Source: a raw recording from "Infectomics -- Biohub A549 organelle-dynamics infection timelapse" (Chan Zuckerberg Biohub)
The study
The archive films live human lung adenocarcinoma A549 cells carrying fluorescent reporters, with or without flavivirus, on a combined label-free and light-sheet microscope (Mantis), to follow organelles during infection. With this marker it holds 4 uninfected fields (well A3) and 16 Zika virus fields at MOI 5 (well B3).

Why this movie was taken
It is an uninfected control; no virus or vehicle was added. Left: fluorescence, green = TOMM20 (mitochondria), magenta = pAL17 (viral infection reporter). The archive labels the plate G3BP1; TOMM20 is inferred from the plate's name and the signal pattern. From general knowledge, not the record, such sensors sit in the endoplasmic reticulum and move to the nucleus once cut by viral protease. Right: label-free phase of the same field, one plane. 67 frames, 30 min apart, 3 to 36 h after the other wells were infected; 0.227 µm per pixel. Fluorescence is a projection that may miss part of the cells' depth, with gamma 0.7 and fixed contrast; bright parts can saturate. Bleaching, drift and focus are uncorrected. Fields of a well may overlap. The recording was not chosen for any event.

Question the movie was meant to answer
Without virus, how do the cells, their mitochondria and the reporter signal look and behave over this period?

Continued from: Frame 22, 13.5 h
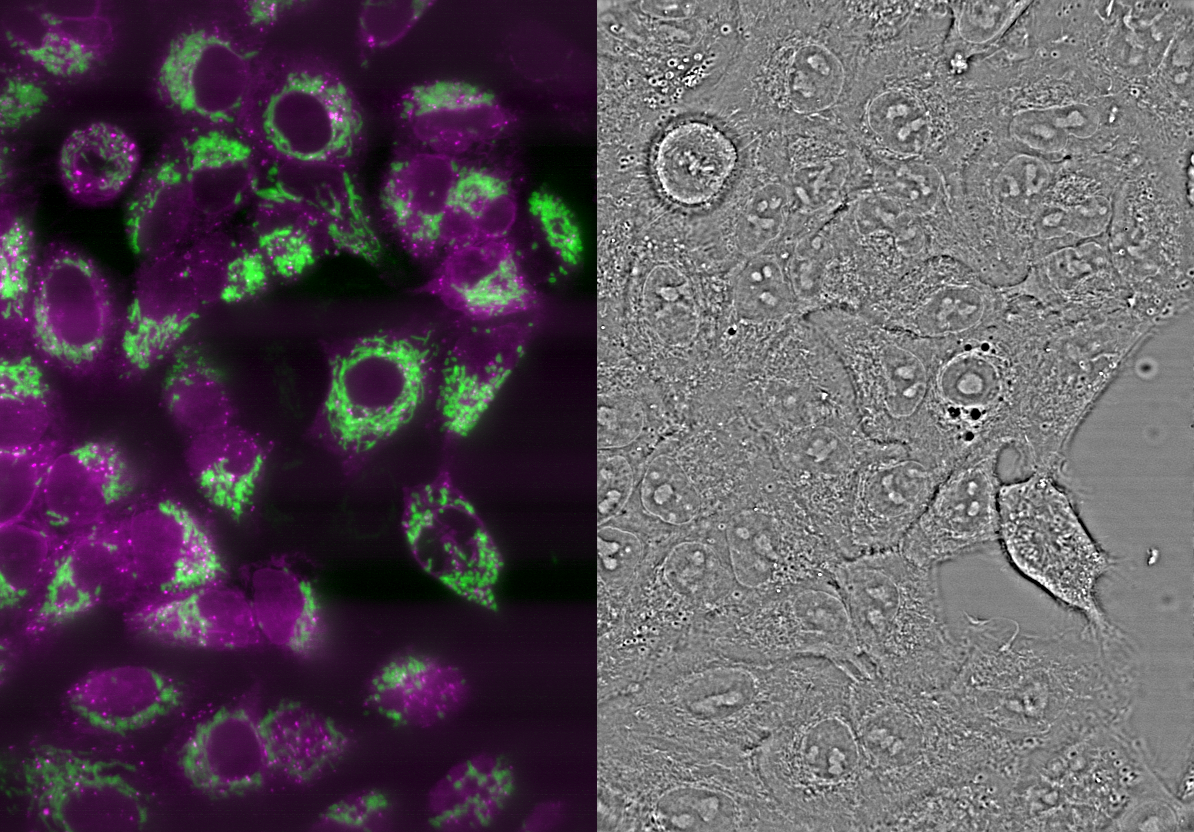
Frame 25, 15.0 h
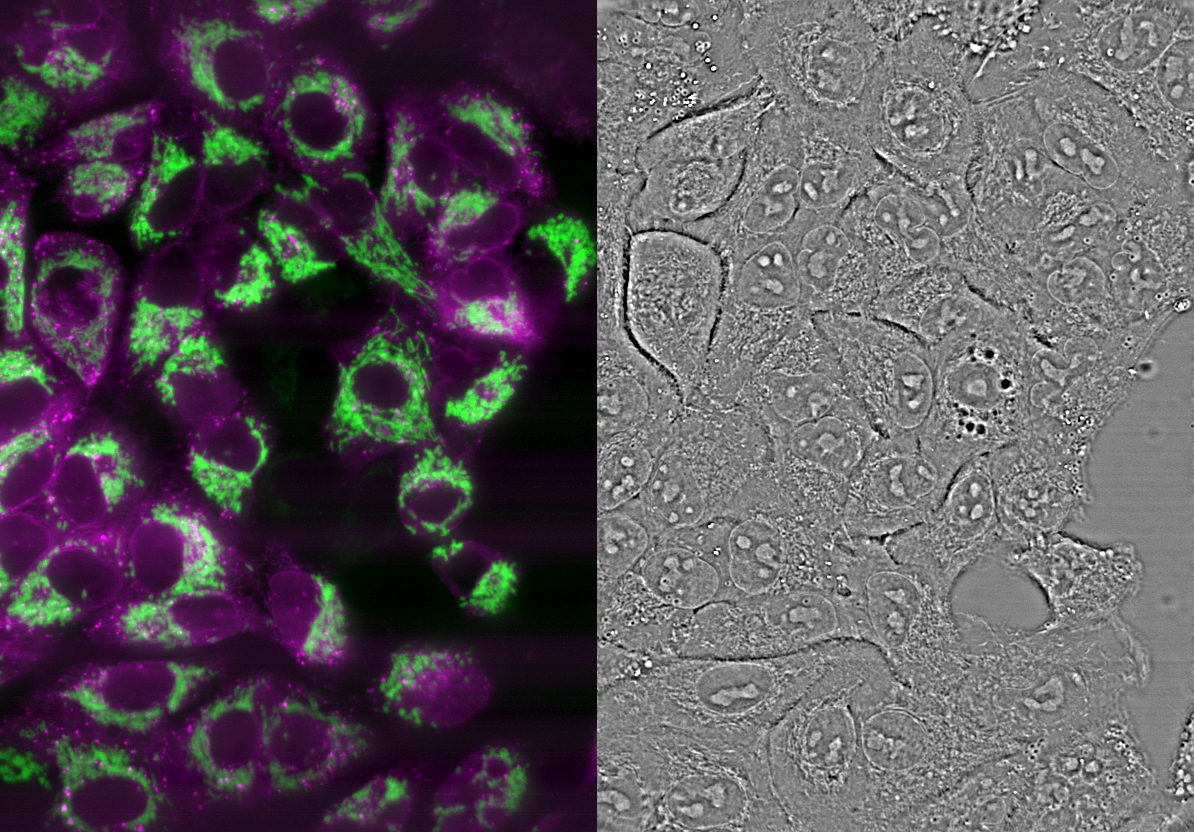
Both mitotic cells divide, about 30 min apart. The one on the crowded side has cleaved into two touching spheres by 14.0 h. These bleb at 14.5 h and are flat, with nuclei, by 15.0 h. The gap-edge cell first completes rounding, with short mitochondria ringing a dark centre at 14.0 h, and has two daughters by 14.5 h. Their mitochondria already differ at 15.0 h: one daughter's surround its nucleus, while most of its sister's form a cap on the far side, perhaps following different centrosome positions. As the daughters spread, the slit closes and the adjoining opening shrinks to a rounded hole.

A reporter-bearing cell below the crowded-side pair pulls in its margins and loses its crisp nuclear outline by 15.0 h, so it is probably entering mitosis.

The vesicle-bearing cell sends filaments outward again without rounding, so its earlier mitochondrial ring was more likely ordinary remodelling. Nuclear rims sharpen again in several interphase cells, supporting focus as the reason they faded.

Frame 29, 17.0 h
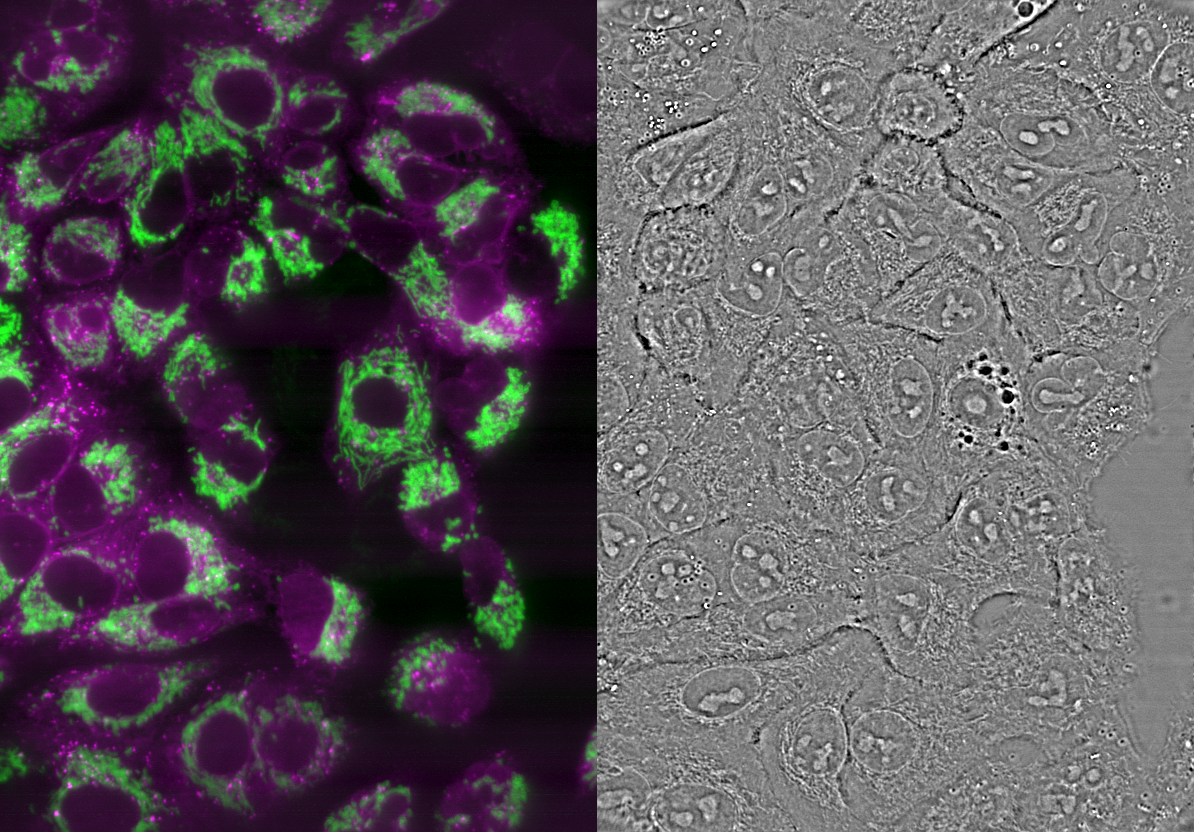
Two more cells divide, including the reporter-bearing cell suspected of entering mitosis. That cell is a sphere at 15.5 h and two round daughters by 16.0 h, which then flatten. Reporter remains concentrated near the centre of the lower daughter while a clearer nucleus appears in its sister, probably because ER and re-forming nuclear membranes are still spreading out.

The second cell keeps its nucleus and perinuclear mitochondrial ring at 15.5 h. By 16.0 h it has rounded around an irregular dark centre, tethered by retraction fibres, and by 16.5 h two blebbing daughters replace it. The vesicle-bearing cell keeps a similar ring without dividing, so this arrangement alone does not predict mitosis.

The gap-edge sisters' mitochondrial difference was transient: by 15.5 h the upper daughter also gathers most of its mitochondria opposite its sister, consistent with centrosome repositioning. Spreading cells shrink the rounded hole to a small crescent.

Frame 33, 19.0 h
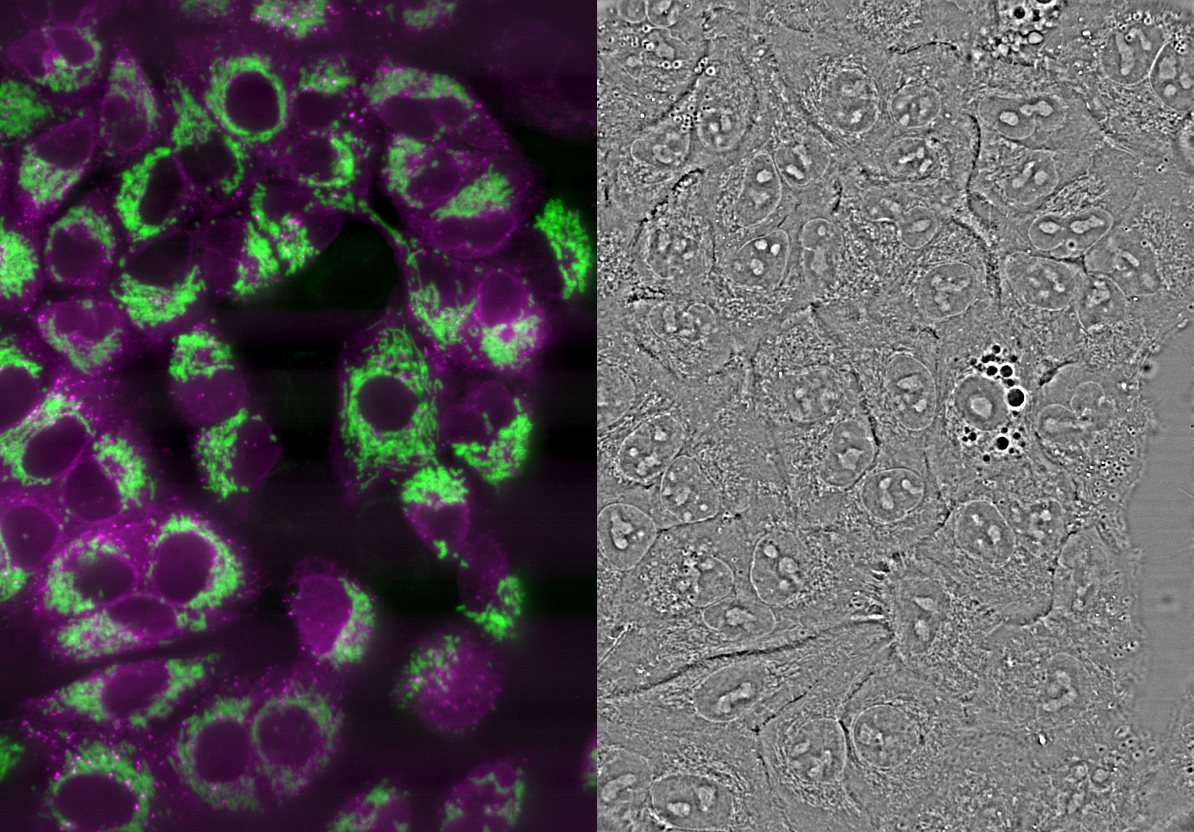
The field shifts back from dividing to recovering: no labelled cell clearly rounds up in these two hours. The daughters that were blebbing at 16.5 h lose their tight outlines by 17.5 h and flatten into the sheet, with distinct nuclei and nucleoli by 19.0 h. The lower one's mitochondria gather along one side of its nucleus from about 18.0 h, as in earlier pairs.

A spread cell beside the large unlabelled cell shows that interphase cells also rearrange. Its nucleus moves toward its mitochondrial cluster by 18.5 h, while a narrow process lined with thin mitochondria stretches back toward the crowd. It is probably migrating and leaving a tail, with microtubules guiding the mitochondria, although the filaments might belong to its neighbour.

Spreading cells appear to seal the small crescent. In the vesicle-bearing cell the dark vacuole-like bodies enlarge, the biggest from about 2.8 to 3.6 µm across, probably by fusing or taking up fluid, while its mitochondria extend and it does not divide. Reporter haze and rims persist in several cells, with no sustained nuclear accumulation.

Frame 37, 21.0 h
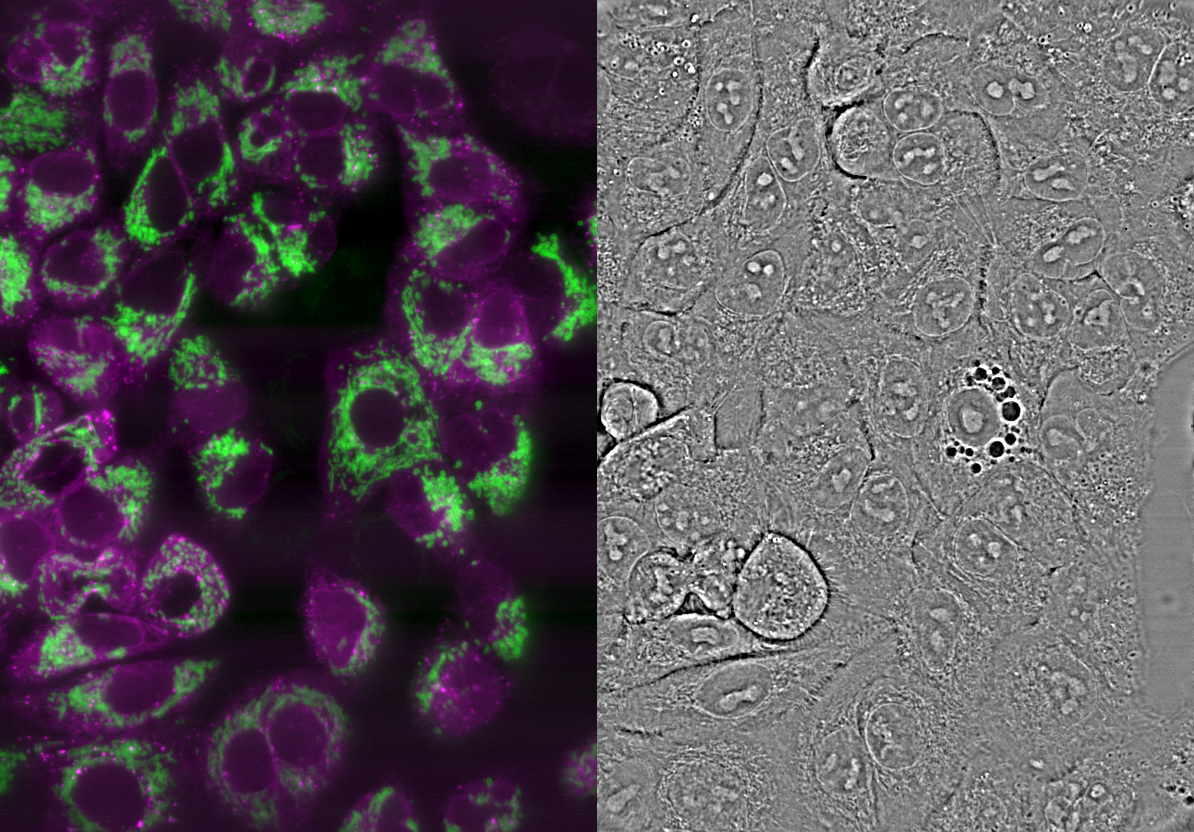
Division resumes after the lull. The upper cell with a mitochondrial ring contracts at 20.0 h, is rounded at 20.5 h with mitochondria around a dark centre, and is two daughters by 21.0 h. Two touching reporter-bearing cells on the crowded side follow. The left one rounds around a small dark centre by 20.5 h and is two blebbing bodies by 21.0 h, when its partner is a sphere with short mitochondria and retraction fibres. Their closeness in time again fits sister cells sharing a cell-cycle schedule, but chance is possible.

Beside them, another cell pulls in its margins, with reporter concentrated at its edge and mitochondria around an irregular dark nucleus, probably approaching mitosis. A sphere at the field edge may also be dividing.

The cell beside the large unlabelled one retracts its mitochondria-lined tail. By 20.5 h the tip has drawn back from the crowd to the edge of its nucleus, leaving thin retraction fibres along its former path, and the mitochondria it carried fold around the nucleus. The process was therefore the rear of this cell as it moved away from the crowd, and the mitochondria returned as the tail let go, probably when its rear adhesions failed. Non-dividing cells still show no sustained nuclear reporter accumulation.

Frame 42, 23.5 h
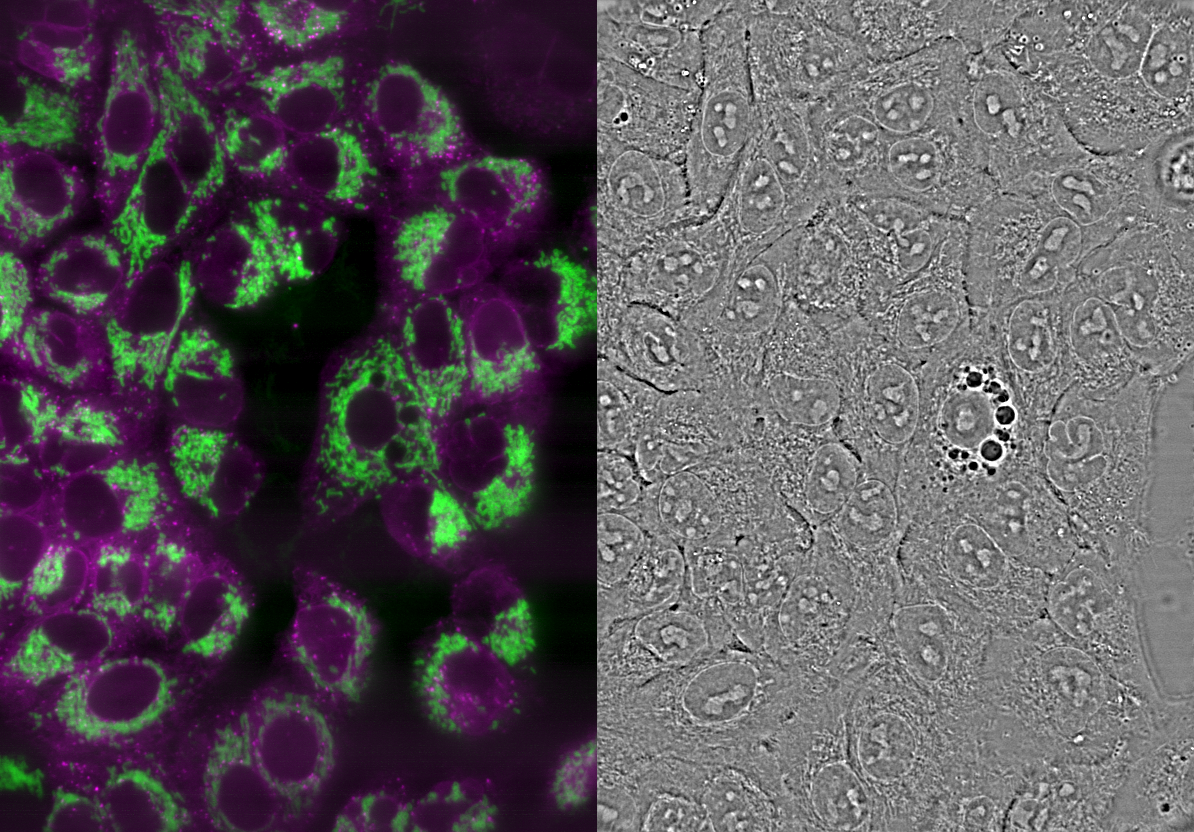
The crowded side finishes its cluster of divisions, then returns to recovery. The sphere beside the blebbing pair pinches into a blebbing hourglass by 21.5 h and is two daughters by 22.0 h. The cell suspected of approaching mitosis shows two separated bands in phase at 21.5 h, probably anaphase chromosomes, while mitochondria and reporter line the elongated centre; two daughters follow. A lower cell is fastest: still spread at 21.0 h, it is rounded with retraction fibres at 21.5 h, cleaving with large blebs at 22.0 h and two flat daughters by 22.5 h. Their nuclei enlarge and mitochondria gather again by 23.5 h, with no sustained nuclear reporter rise.

In the vesicle-bearing cell, mitochondria increasingly surround round voids matching the largest dark bodies in phase, which are almost 4 µm across by 23.5 h. The bodies therefore take up real space and push mitochondria aside. Their low-density contrast suggests fluid-filled vacuoles; no marker identifies their membrane.

A granular sphere at the opposite field edge persists from 22.0 h, longer than the mitotic spheres here, so it may be dying or loosely attached.

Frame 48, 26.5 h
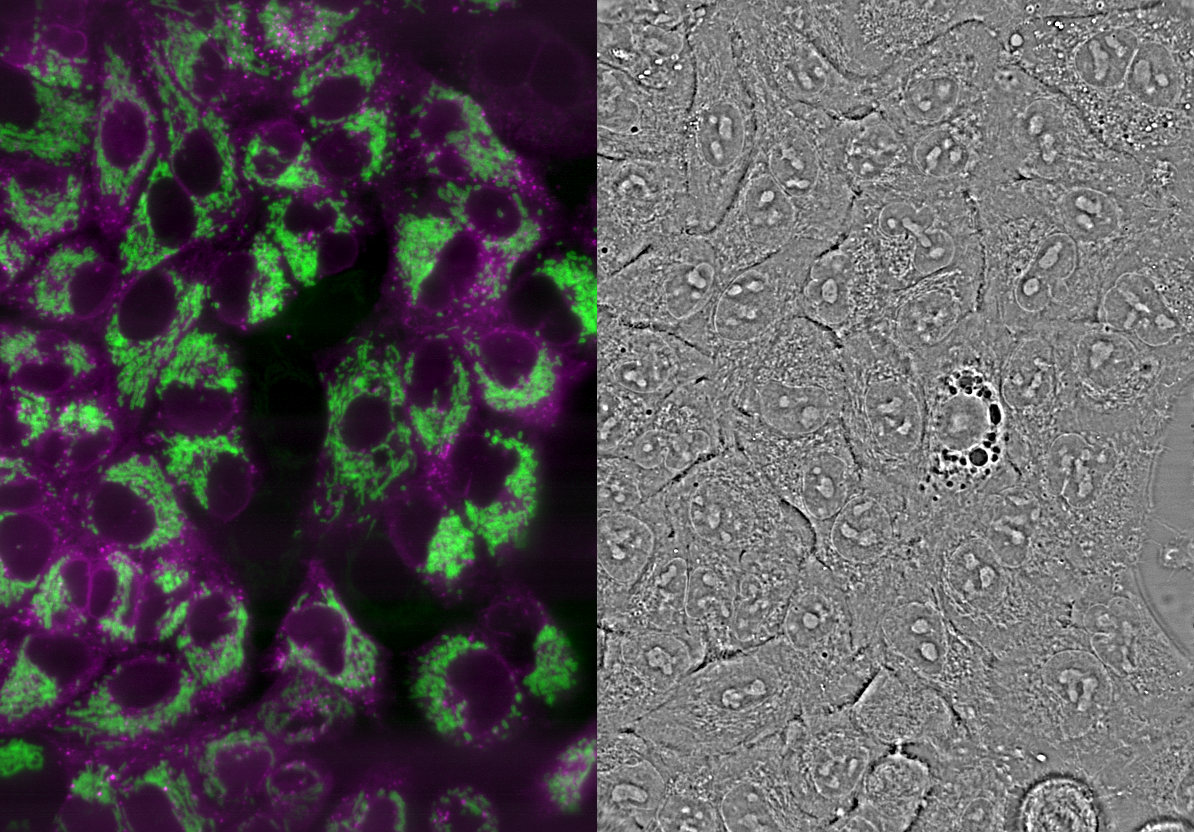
Division restarts along the lower edge of the crowd with two neighbouring cells, one after the other. The first pulls in its margins at 24.5 h, shows two separating bands, probably anaphase chromosomes, at 25.0 h, and has split into two bodies by 25.5 h. The cell touching it, with a large oval nucleus, still keeps that nucleus at 25.0 h. By 25.5 h it has rounded, with mitochondria and reporter around an irregular darker centre. At 26.0 h bar-like chromosomes line up across it on a body held by retraction fibres, and by 26.5 h two daughters lie there. Nuclear breakdown and rounding thus fit within 30 min, as in the other cells. A cell at the field edge has also rounded by 26.0 h and stays spherical, probably in mitosis.

In the vesicle-bearing cell, the largest round voids among the mitochondria shrink slightly, while phase shows smaller, more irregular dark bodies. Their summed area barely changes, so the vacuole-like bodies are probably being squeezed, split or moved in depth rather than used up.

Flat margins advance into the open gap, shrinking it from roughly 440 to 170 µm² in view. The granular sphere I suspected of dying is gone by 24.5 h, so its fate is unresolved. Non-dividing cells still show no sustained nuclear reporter rise.

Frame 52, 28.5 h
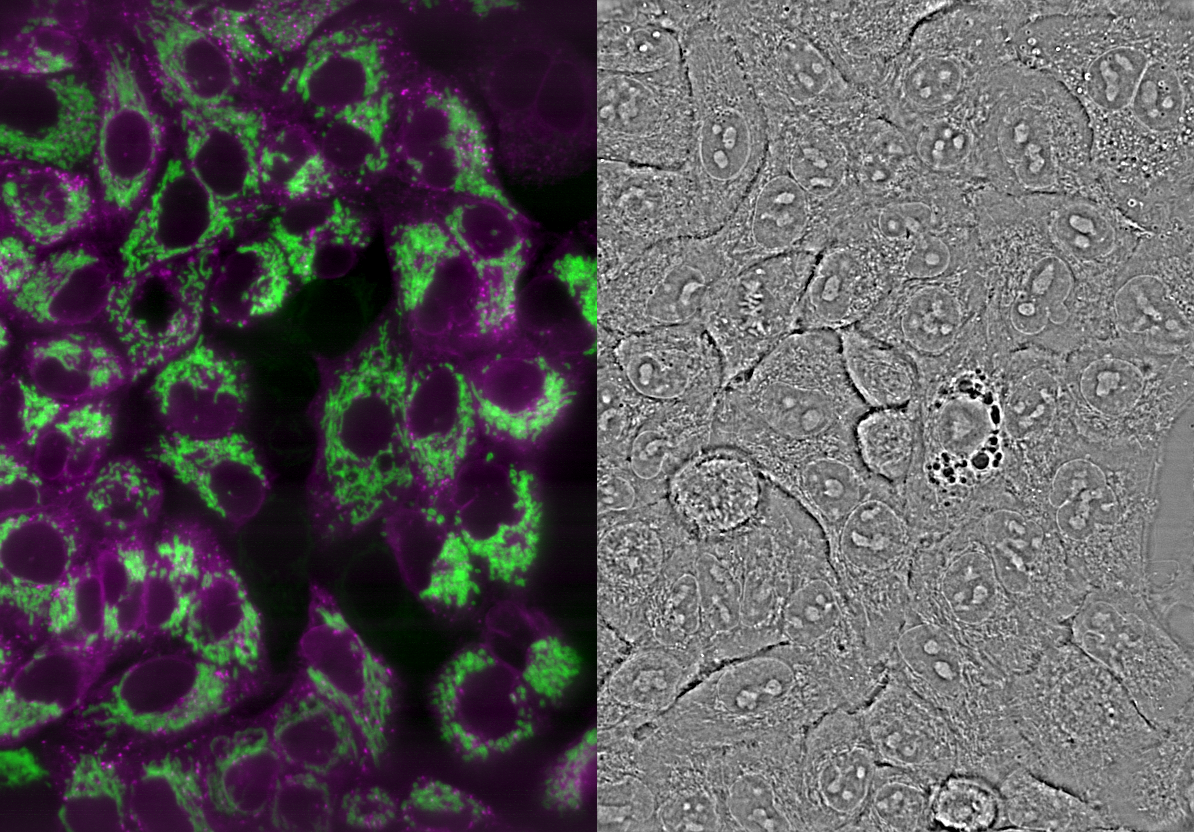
Three cells in the middle of the sheet enter mitosis at different speeds. The nearly unlabelled cell beside the vesicle-bearing one is fastest: it pulls in its margins at 27.5 h, is a sphere at 28.0 h and two daughters by 28.5 h. Both remain almost dark, as expected if low label expression is inherited. A labelled neighbour rounds on retraction fibres at 27.5 h, with short mitochondria scattered around its centre, but is still an undivided sphere at 28.5 h. It may be taking longer to align its chromosomes and satisfy the spindle checkpoint. The third cell keeps its nucleus until 28.0 h; by 28.5 h phase shows bar-like chromosomes, and an irregular dark centre replaces its hazy nucleus while it is still fairly flat. Nuclear breakdown can therefore precede full rounding.

The lower-edge daughters flatten around nuclei with nucleoli. The vesicle-bearing cell keeps its large dark bodies and does not divide. Non-dividing cells show no sustained nuclear reporter rise.

